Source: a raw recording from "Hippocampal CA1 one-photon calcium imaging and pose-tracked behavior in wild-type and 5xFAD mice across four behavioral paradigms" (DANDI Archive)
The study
A collection of 201 sessions from 47 mice in open fields and a contextual fear task, some given saline or the NMDA-receptor blocker MK-801. It was made for asking how CA1 cells represent place, movement, objects and context across days, genotypes and treatments.

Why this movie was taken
It is one of many routine sessions, not chosen for what it shows. Wild-type male F40, 11 months old, moves freely in a round 98 cm arena on day 3 of 3, one day after saline (control), with no injection today. A head-mounted miniscope images dorsal CA1 through a GRIN lens; GCaMP6s brightens as calcium rises. Left: fluorescence at fixed contrast. Right: local dF/F above each pixel's 30th percentile, diffuse background removed, black 0 to white +29.6%; field-wide changes show only on the left. The 59.43 s clip starts 126 s into the session; 178 frames, each averaging 10 (about 0.34 s), so fast events are blurred. Pixels 2.49 µm. The authors' video is motion-corrected and lossily compressed, leaving blocky texture. Behaviour scoring: by the wall throughout, mean speed 0-1 cm/s; the animal is not shown.

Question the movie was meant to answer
Which CA1 cells show calcium changes during this minute, when and where, and how do they relate to behaviour?

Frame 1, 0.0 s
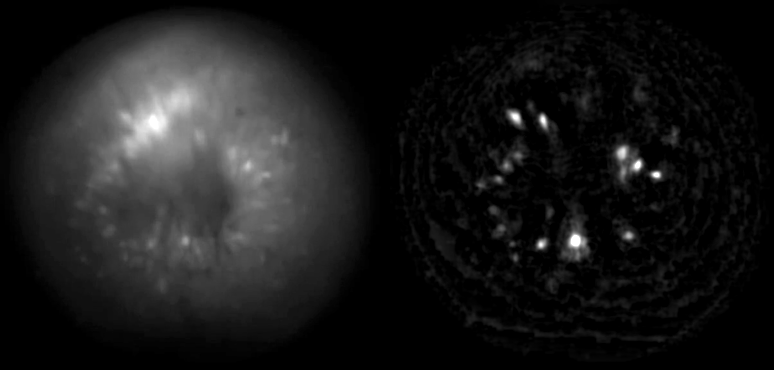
The recording samples dorsal CA1, where densely packed pyramidal cells, shaped by local interneurons, turn CA3 and entorhinal input into sparse firing. When a cell fires a burst, voltage-gated channels (and NMDA receptors during strong dendritic input) admit calcium. GCaMP6s then brightens and fades over roughly a second or more, so each transient is a smeared record of recent spiking. In running mice, many CA1 cells fire as place cells. This wild-type male instead stays nearly still by the wall, where other work links CA1 firing to sharp-wave ripples, though some cells also code the current location. The minute tests which cells stay active with little movement, and whether they fire singly or together.

CA1 is already sparsely active: about eight compact, soma-sized sources, probably pyramidal cells, stand well above their own baselines, with fainter ones among them. The strongest reaches the display ceiling, and its halo is probably scattered light or out-of-focus processes. Several neighbours across the dim centre are elevated together, suggesting shared recent activity, but one frame cannot separate onset from decay. The brightest patch of raw fluorescence contains only modest relative change, so much of it is probably resting indicator, dense expression or out-of-focus tissue rather than current firing.

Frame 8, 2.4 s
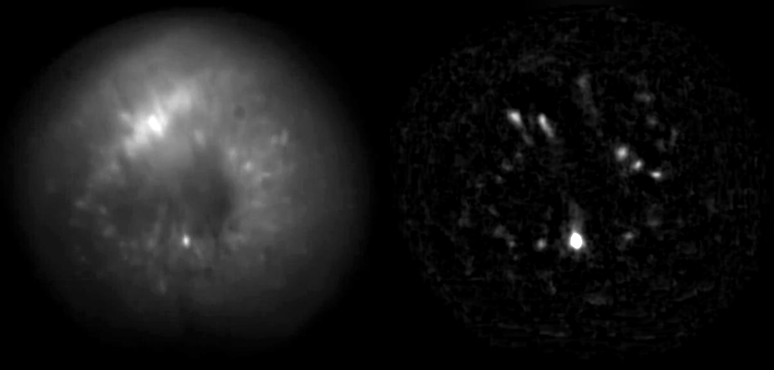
CA1 is mostly winding down from activity that preceded the clip, while one cell keeps firing. The trio on one side of the dim centre and the smaller sources flanking the strongest cell fade smoothly over 2.4 s, as expected when spiking stops, pumps and exchangers clear calcium and GCaMP6s slowly releases it. Their parallel decline means the earlier co-elevation was largely decay, so the cells were probably active within a few seconds of each other, though their onsets are unseen.

The strongest cell does the opposite: its soma brightens in raw fluorescence by about 1.7 s and stays high, so it probably fired again, independently of its neighbours. Its surrounding glow shrinks meanwhile, so the halo was not only light scattered from this soma; nearby neuropil or cells probably contributed.

Near the bright patch, one of the paired cells gains a tail toward the centre at 1.3 s, perhaps calcium in a dendrite or an overlapping neighbour. With so few cells rising, nothing here resembles a new population burst.

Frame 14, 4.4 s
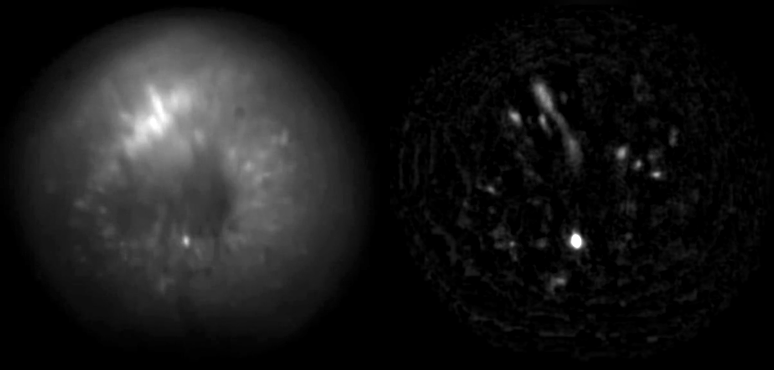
A new elongated CA1 signal appears beside the bright patch, either one pyramidal cell seen with part of its dendrite or several overlapping cells that fire together. Its outer end appears at about 3.4 s with a faint haze nearer the dim centre. By 3.7 s the two join into one streak roughly 0.2 mm long, which is brighter still at 4.4 s and stands out in raw fluorescence. Both ends rise within a frame or two, so spread along it is not resolved; back-propagating spikes would fill it faster than this sampling. Apical dendrites in dorsal CA1 run mostly away from a lens placed above, so such a long in-plane process is not the obvious reading, and off-axis lens blur could stretch sources toward the centre.

The paired cell alongside fades as the streak grows, so they are separate sources. Two weaker sources also rise around 3.0 s, one beyond the strongest cell, so activity is staggered rather than synchronous.

The strongest cell stays high but dims slightly in raw signal, and its centre-pointing plume fades, while the trio keeps decaying.

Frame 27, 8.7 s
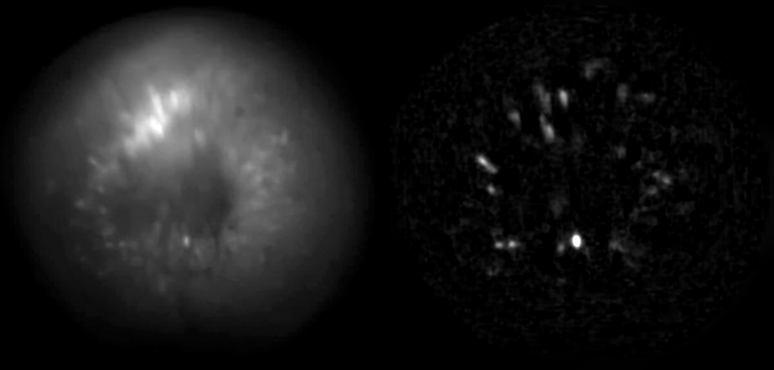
CA1 passes through about four seconds of mostly decay and then recruits a scattered group of cells almost together. The streak loses its inner end by about 6.7 s while its outer part lingers. Calcium clears faster from thin dendrites, which have more membrane per volume, so this fits a soma with its dendrite, although two overlapping cells could also decay at different rates. The strongest cell dims only gradually, and the trio keeps fading. Two adjacent small sources light up together by 6.7 s, so the lull is not silence.

At 8.1 s the paired cell beside the streak regains its centreward extension. By 8.7 s this brightens, and an elongated cell on the flank, its neighbour, a cell beside the bright patch and several fainter sources rise too. Their spread around the dim centre suggests shared input. In a nearly still mouse, a sharp-wave ripple is plausible, but without electrical recording that is a guess. The strongest cell holds its position, which argues against lateral tissue shift as the cause.

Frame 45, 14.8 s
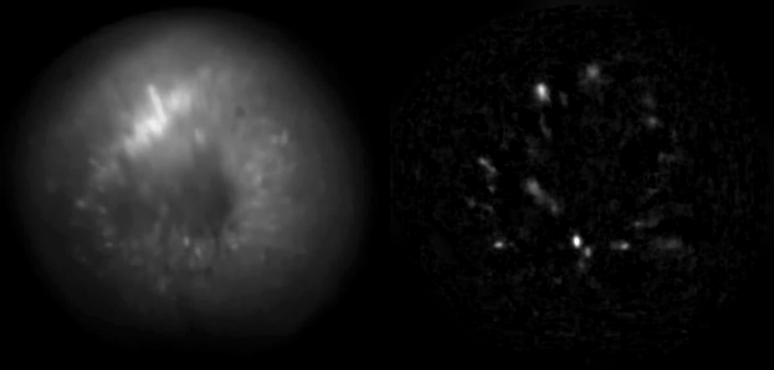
The scattered group recruited near 8.7 s mostly winds down, and CA1 returns to firing in small sets, with little sign of another broad burst. The elongated flank cell fades over several seconds. At 10.1 s a source beyond the bright patch rises together with one or two beside the strongest cell's flank, one of which stays active from then on.

The clearest new event is at 12.4-12.8 s, when the outer part of the streak that first lit at 3.4 s flares as a compact, soma-sized source and then holds, sharpening a thin line in raw fluorescence. The part nearer the dim centre stays faint, and only a weak tail reaches toward the paired cell. A cell body firing without its former inner end favours overlapping cells over one soma with its dendrite, though selective dendritic calcium entry remains possible.

The strongest cell fades along one smooth curve, halving about every 7 s with no step up. A single slow decay after its early burst is therefore enough, and continued firing need not be assumed. A diffuse band in the dim centre appears at 10.7 s, largely vanishes within a second and returns at 14.8 s. It may be out-of-focus dendrites or neuropil, but a slight focus change could mimic this.

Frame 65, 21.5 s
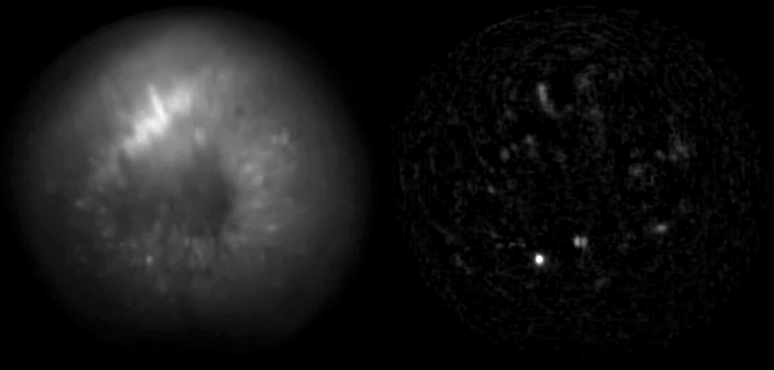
CA1 keeps recruiting small, changing sets of cells, ending with a strong burst in one. The outer end of the streak and the formerly strongest cell fade slowly until about 19 s. Meanwhile three small sources in a row beside that cell become active one after another between about 14.4 and 17.1 s; two of them had already lit at 6.4 s, so they are returning. At about 18 s a pair on the opposite flank and a cell below the bright patch rise together, then weaken by 20.5 s, so brief co-activity recurs on a smaller scale than at 8.7 s.

At 19.5 s a line lights beside the fading outer end of the streak, and by 19.8-20.1 s it reaches toward the dim centre. The outer end itself does not rise with it, so this is probably another overlapping cell or process, not renewed spikes in the same soma and dendrite. At 20.1 s a close neighbour of the formerly strongest cell lights alongside it.

A cell near the row gives a small transient at 18.1-18.5 s, decays, then climbs from 20.5 s to the display ceiling by 21.5 s and stands out in raw fluorescence, probably a burst of several spikes built up over about a second.

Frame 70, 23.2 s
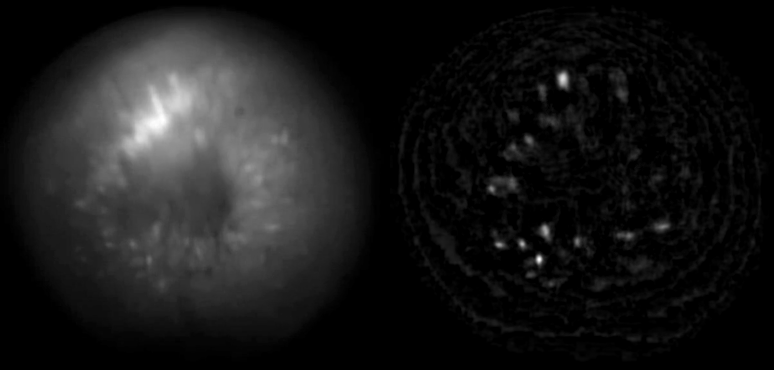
CA1 moves from one cell's burst to the widest recruitment since 8.7 s, but the cells join in steps. A cell in the row beside the bursting cell rises at 21.8 s. By 22.2 s a close neighbour toward the dim centre and an elongated source near the flank cell follow, then another row cell at 22.5 s. A side group appears at 22.8 s, along with a cell beside the streak that brightens further by 23.2 s and sharpens a second line in raw fluorescence. A single sharp-wave ripple usually lasts about a tenth of a second, so onsets spread over a second suggest repeated ripples or changing input, although slow indicator rise blurs timing.

The bursting cell already decays, so it probably fired briefly. The formerly strongest cell and its partner fade too, as does the streak. Edge rings suggest a field-wide brightness change, making the faintest sources uncertain; the compact bright ones are probably real.

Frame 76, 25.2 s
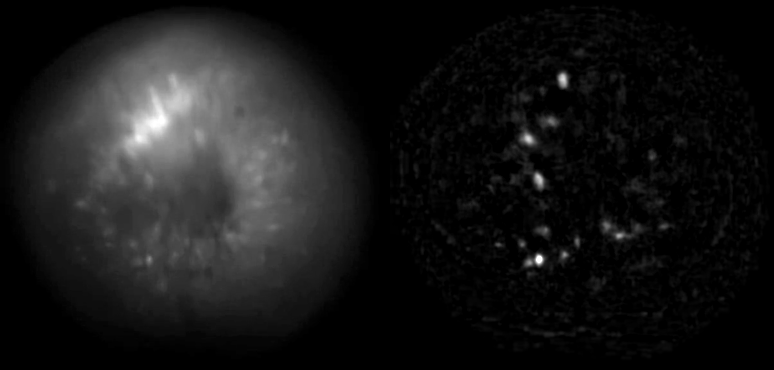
CA1 lets part of the recent recruitment lapse while other cells keep joining one by one, so this looks like rolling turnover rather than one shared burst. The cell beside the streak peaks at about 23.5 s and then loses roughly a fifth of its raw signal by 25.2 s, as slow decay after a single burst would. A cell below the bright patch rises over 23.5-23.8 s and holds, while two small neighbours of the row appear at 23.5 s. The row cell that burst at 21.5 s first decays, then climbs from 24.2 s to a higher raw peak by 24.5 s. That rebound implies renewed spiking, a second and larger burst.

At the edge of the dim centre, a silent cell becomes visible at 24.5 s and strengthens through 25.2 s, as GCaMP6s would if spikes kept adding calcium. On the opposite flank, an elongated source brightens and a neighbour joins from 24.8 s as the original flank cell fades.

The side group disappears along with the edge rings, so its earlier rise was uncertain; the compact cells outlast the rings, supporting real calcium signals. Staggered onsets over two seconds make a single ripple an insufficient explanation.

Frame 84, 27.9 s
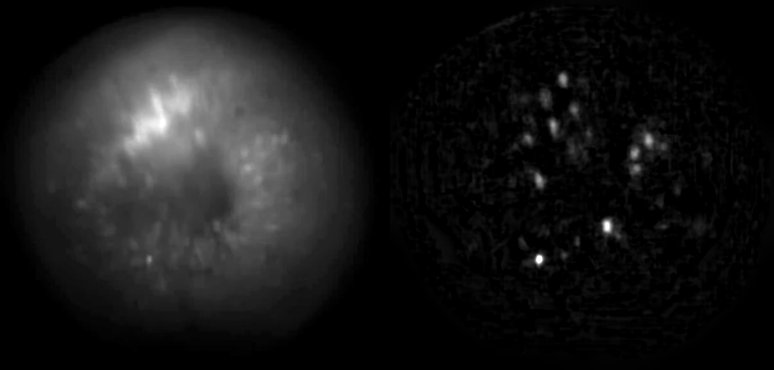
CA1 continues its rolling turnover, with one strong burst and then two new local groups. The neighbour of the elongated flank source, only weakly active at 25.2 s, jumps to the display ceiling by 26.2 s. Weak activity again precedes the strong event, as at 21.5 s. Although its displayed signal stays at or near the ceiling, its raw fluorescence peaks at about 26.7 s and has lost nearly a quarter by 27.9 s, so slow indicator decay explains its persistence without continued spiking. The elongated source fades meanwhile, so the two are probably separate cells.

Farther along that flank, adjacent cells rise in turn: one by 26.2 s, a second at 26.5 s and a third between them by 27.5 s. At 27.9 s three sources near the bright patch appear within one frame, hinting at shared input, although slow sampling could hide their order. With the animal nearly still, these onsets are unlikely to reflect travel through place fields; changing internal input or ripples are plausible but untested.

The bursting row cell dips by about 26 s, then climbs to a new raw peak at 26.9 s, its third burst since 21.5 s, while its smaller neighbours fade.

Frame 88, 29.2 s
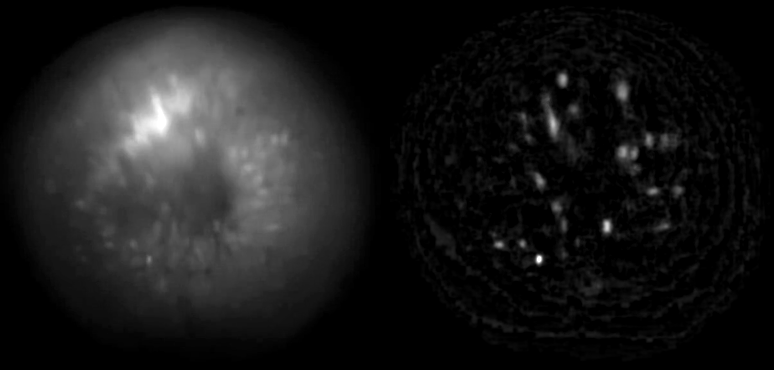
CA1 widens its rolling turnover into many small recruitments over about a second, while its two brightest cells keep fading from bursts about two seconds earlier. Beside the bursting row cell, one neighbour rises at 28.2 s and another at 28.5 s. On the flank, a cell beside the recently active group appears at 28.5 s and matches its neighbour by 28.9 s. A cell beyond that group, last weakly active near 9 s, emerges at 28.9 s and strengthens by 29.2 s, as do weaker sources farther down the flank. Such scattered, stepwise onsets suggest sustained or repeated input, possibly several ripples, more than one synchronous event.

Within the bright patch, two spots join into a streak by 28.5 s, and the raw signal strengthens there. They may therefore be parts of one soma and dendrite, so the count of three sources at 27.9 s may be too high, though overlap remains possible.

Edge rings return at 28.9-29.2 s, making the latest faint sources uncertain; the compact cells that rose earlier are more secure.

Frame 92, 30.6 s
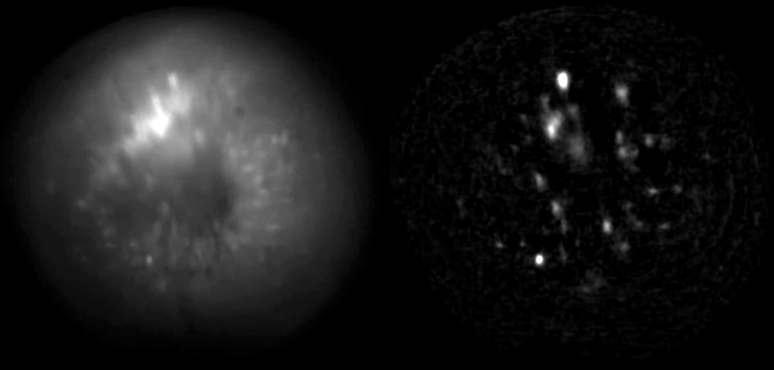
CA1 shifts strong activity into and beside the bright patch, then recruits several separated cells at once as earlier flank activity decays. A cell on the patch's outer edge, the one that burst near 23.5 s, reaches the display ceiling by 29.9 s. Its raw fluorescence keeps climbing through 30.6 s, so spikes probably continued for about a second.

The streak within the patch does not fill evenly: its centreward half brightens over about a second while the outer tail stays faint. At 30.6 s another spot lights up alongside it, off the streak's axis, favouring at least one overlapping neighbour over a single soma with its dendrite.

In that same frame the bursting row cell, which had been decaying, starts its fourth burst, two cells on the far side of the dim centre appear, and a small source lights beside the fading flank pair. A diffuse plume toward the dim centre strengthens too, perhaps calcium in out-of-focus dendrites or neuropil. So many starts within about 0.3 s make shared input, such as a ripple, more plausible here than in the preceding seconds, though without electrical recording it remains a guess. Compact cells elsewhere stay sharp, making a focus change less likely.

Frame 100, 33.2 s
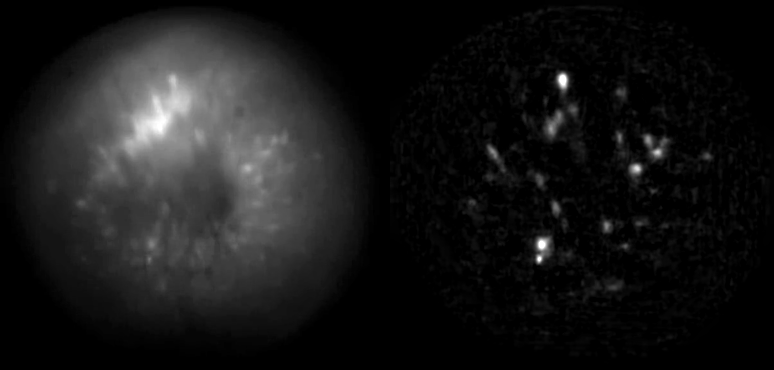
CA1 shifts its strongest new firing to the row and the flank as activity in the bright patch declines. The original row cell completes its burst at 30.9 s and then decays. A neighbour touching it appears weakly at 31.9 s, grows by 32.9 s, then reaches the display ceiling and stands out in raw fluorescence at 33.2 s. Sparse spikes probably preceded a burst, as in several earlier cells. Their opposite time courses show two separate sources.

On the flank, a small cluster strengthens from 31.6 s, one member outgrowing its neighbours by 32.9 s. A nearby cell emerges then and brightens sharply at 33.2 s, alongside a thin streak beside the bright patch, perhaps a dendrite. These near-coincident rises in separated places could reflect shared input, but the cluster's earlier start argues against one event driving everything.

The plume disappears between 30.9 and 31.6 s, fast for GCaMP6s decay, so a background or focus contribution now seems more likely than I suggested. The patch's outer-edge cell looks constant at the display ceiling, but its raw signal peaks at 30.9 s and falls by about a fifth by 33.2 s, so its burst has probably ended and only slow decay remains.

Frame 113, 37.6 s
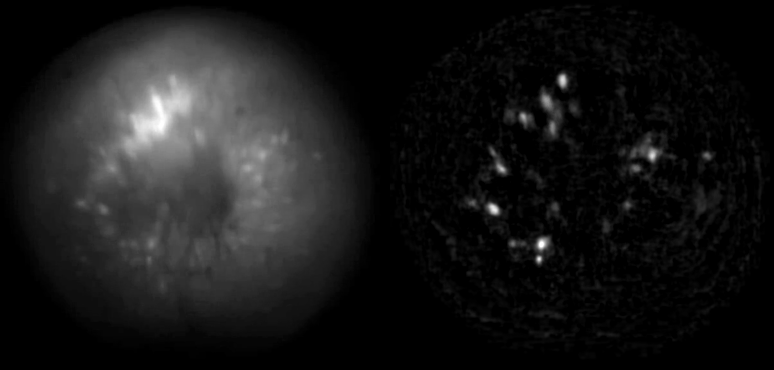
CA1 first lets the previous wave decay, then starts a new round of recruitment at several sites. The thin streak beside the bright patch, visible mainly at its outer part at 33.2 s, gains a broad inner end by 33.9 s that peaks near 34.6 s while the outer part stays level. Such a lag of about a second is too long for spikes invading one dendrite, so overlapping cells firing in turn fit better than a soma with its process. Meanwhile the flank cell and its cluster decline through 36.9 s, and the patch's outer-edge cell dims slowly.

From 36.9 s two spots within the patch and a neighbouring pair rise, sharpening further by 37.6 s in step with stronger raw fluorescence. Over the same last step a silent cell below the streak brightens abruptly, so a burst need not follow visible weak activity, and one flank-cluster member jumps as well. The row cell that burst at 33.2 s also recovers, implying renewed spiking, while the original row cell stays comparatively dim. Shared input is plausible, but the patch leads. The centreward plume appears around 34.5-35.6 s and again briefly near 37 s, favouring background or focus changes.

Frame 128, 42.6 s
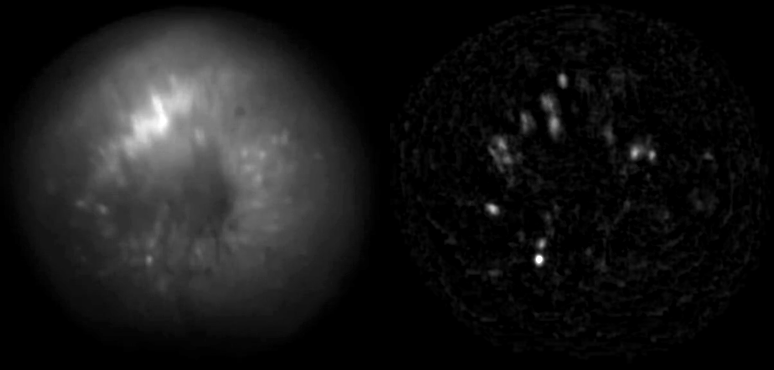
CA1 briefly recruits separated cells together, then drifts into decay with little new firing. One of the two touching row cells, the burster of 33.2 s, peaks at 38.3 s. By 38.6-38.9 s its partner, the row cell active since 21.5 s, bursts again, a second flank-cluster member matches its already active neighbour, and the streak beside the bright patch lights farther toward the centre. These three starts within about two frames make shared input, perhaps a ripple, plausible.

The streak brightens at its outer part and at a new innermost spot while the middle, strongest at 34.6 s, only decays. One soma with its dendrite would not skip its middle, so overlapping cells are the better reading. By 42.6 s a mottled patch replaces the line, perhaps neighbouring cells or a slight focus change.

The cell below the streak and the flank pair decay slowly, the first along a smooth curve that needs no further spikes. The partner row cell weakens, then bursts again at 42.3-42.6 s while its neighbour stays dim, so the two can fire independently. Within the bright patch, the centreward spot strengthens by 41.0 s.

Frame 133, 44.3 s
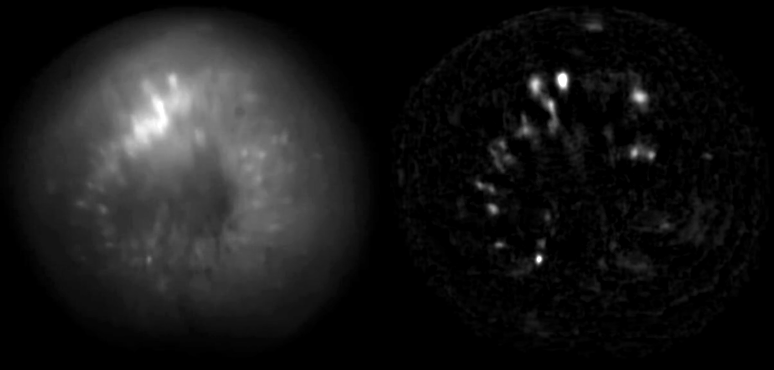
CA1 ends its lull with a new round of recruitment, led by a burst at the bright patch. A cell at the patch's outer edge, apparently the one that burst near 30 s, is only moderately active until 43.3 s, then reaches the display ceiling by 43.6 s and sharpens in raw fluorescence. In that same frame a neighbour and a distant cell beyond the flank pair emerge, both climbing through 44.3 s. That coincidence suggests shared input, perhaps a ripple, while the slower climbs fit continued spikes or GCaMP6s's own rise time.

The event is not wholly synchronous. The patch streak begins sharpening at 43.3 s, when a neighbour of the cell below the other streak also appears; a small source near the row follows at 43.6 s, and another beside that neighbour at 44.3 s. A faint centreward tail from the patch streak, perhaps dendrite, fades by 44.3 s. The partner row cell dims slowly, probably with little new firing.

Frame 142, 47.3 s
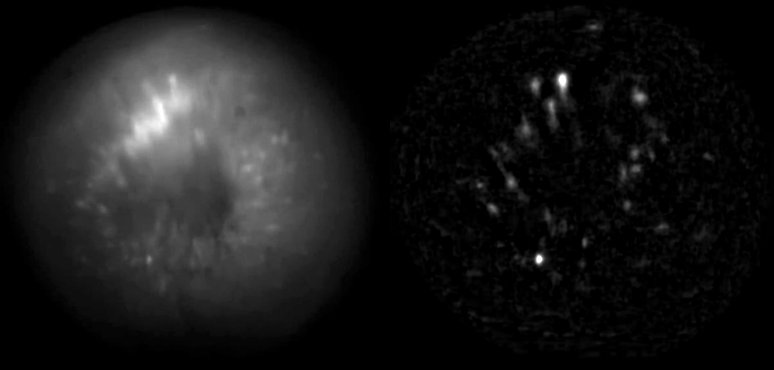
CA1 lets the 43.6 s recruitment fade unevenly while a few separated cells start up in turn. The patch's outer-edge cell looks fixed at the display ceiling for more than three seconds, but its raw fluorescence peaks at about 44.6 s and falls steadily, losing about a sixth by 47.3 s. One burst followed by slow decay is therefore enough. By 47.0 s it gains a faint centreward tail, perhaps calcium in its dendrite or an overlapping neighbour. Its neighbour and the distant cell beyond the flank pair decay slowly, and the flank pair faster.

At 45.3 s a flank cell and a cell near the row become distinct together, then weaken. Edge rings accompany their onset, but both outlast them. Another flank cell follows at 45.7 s, with a neighbour at 47.3 s, again turnover more than one shared burst.

Beside the bright patch, the mottled area shows a thin line by 45.0 s, but a compact source at its centreward end appears only by 46.3 s. That delay is too long for one back-propagating spike and favours separate firing or overlapping cells. The partner row cell dips until about 46.0 s, then returns to the ceiling by 47.0 s, implying a new burst.

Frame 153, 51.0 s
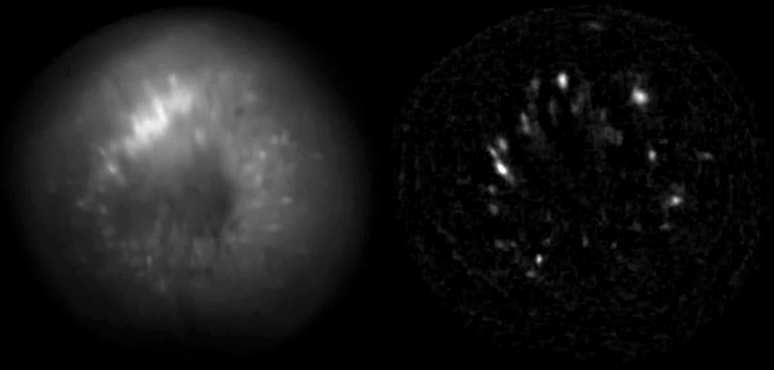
CA1 hands its strongest firing from the row to the streak beside the bright patch and to separate flank cells. The streak's outer end brightens by 48.0 s, a middle segment by 48.7 s, and that segment reaches the display ceiling by 50.4 s, standing out in raw fluorescence. The earlier centreward source fades into a faint tail, and another spot emerges alongside by 49.7 s. Steps this slow are not one spike invading a dendrite; overlapping cells firing separately now fit better, with the middle one probably bursting after weaker spiking.

On the flank, an outer cell and a source nearer the dim centre appear by 48.0 s. The outer cell stays bright for over two seconds, while the other becomes diffuse as it fades. A compact cell follows at 50.0-50.4 s. The cell that joined the 43.6 s recruitment from beyond the flank pair starts rising again at 50.0 s and surges by 51.0 s, implying renewed spiking.

The partner row cell declines steadily, probably with little new firing. The patch's outer-edge cell also loses about a third of its raw signal, so it too is probably quiet and only slowly clearing.

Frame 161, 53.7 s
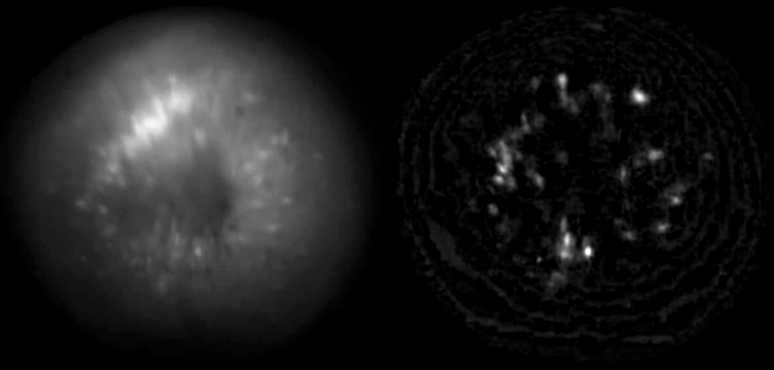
CA1 moves from firing in a few cells to a new local recruitment at the edge of the dim centre, near the row. The flank cell that surged at 51.0 s keeps climbing in raw fluorescence until 52.0-52.4 s and then declines, so its spiking probably continued for about two seconds and stopped. A flank neighbour appears by 52.0 s and holds. The bright patch's outer-edge cell strengthens its centreward tail as its soma dims, perhaps calcium in a dendrite or overlapping neighbour.

The streak beside the patch extends toward the centre by 52.4-52.7 s, then gives way to a mottled cluster by 53.4 s. That is fast for indicator decay alone, so neighbouring cells may have joined, or focus shifted slightly as edge rings returned.

In the largely quiet area near the row, an elongated source and a compact cell become distinct by 53.4 s. Both brighten sharply by 53.7 s, the compact cell reaching the ceiling and standing out in raw fluorescence. Shared input is plausible. Fainter rises elsewhere at 53.7 s are less secure. The partner row cell nearly goes silent.

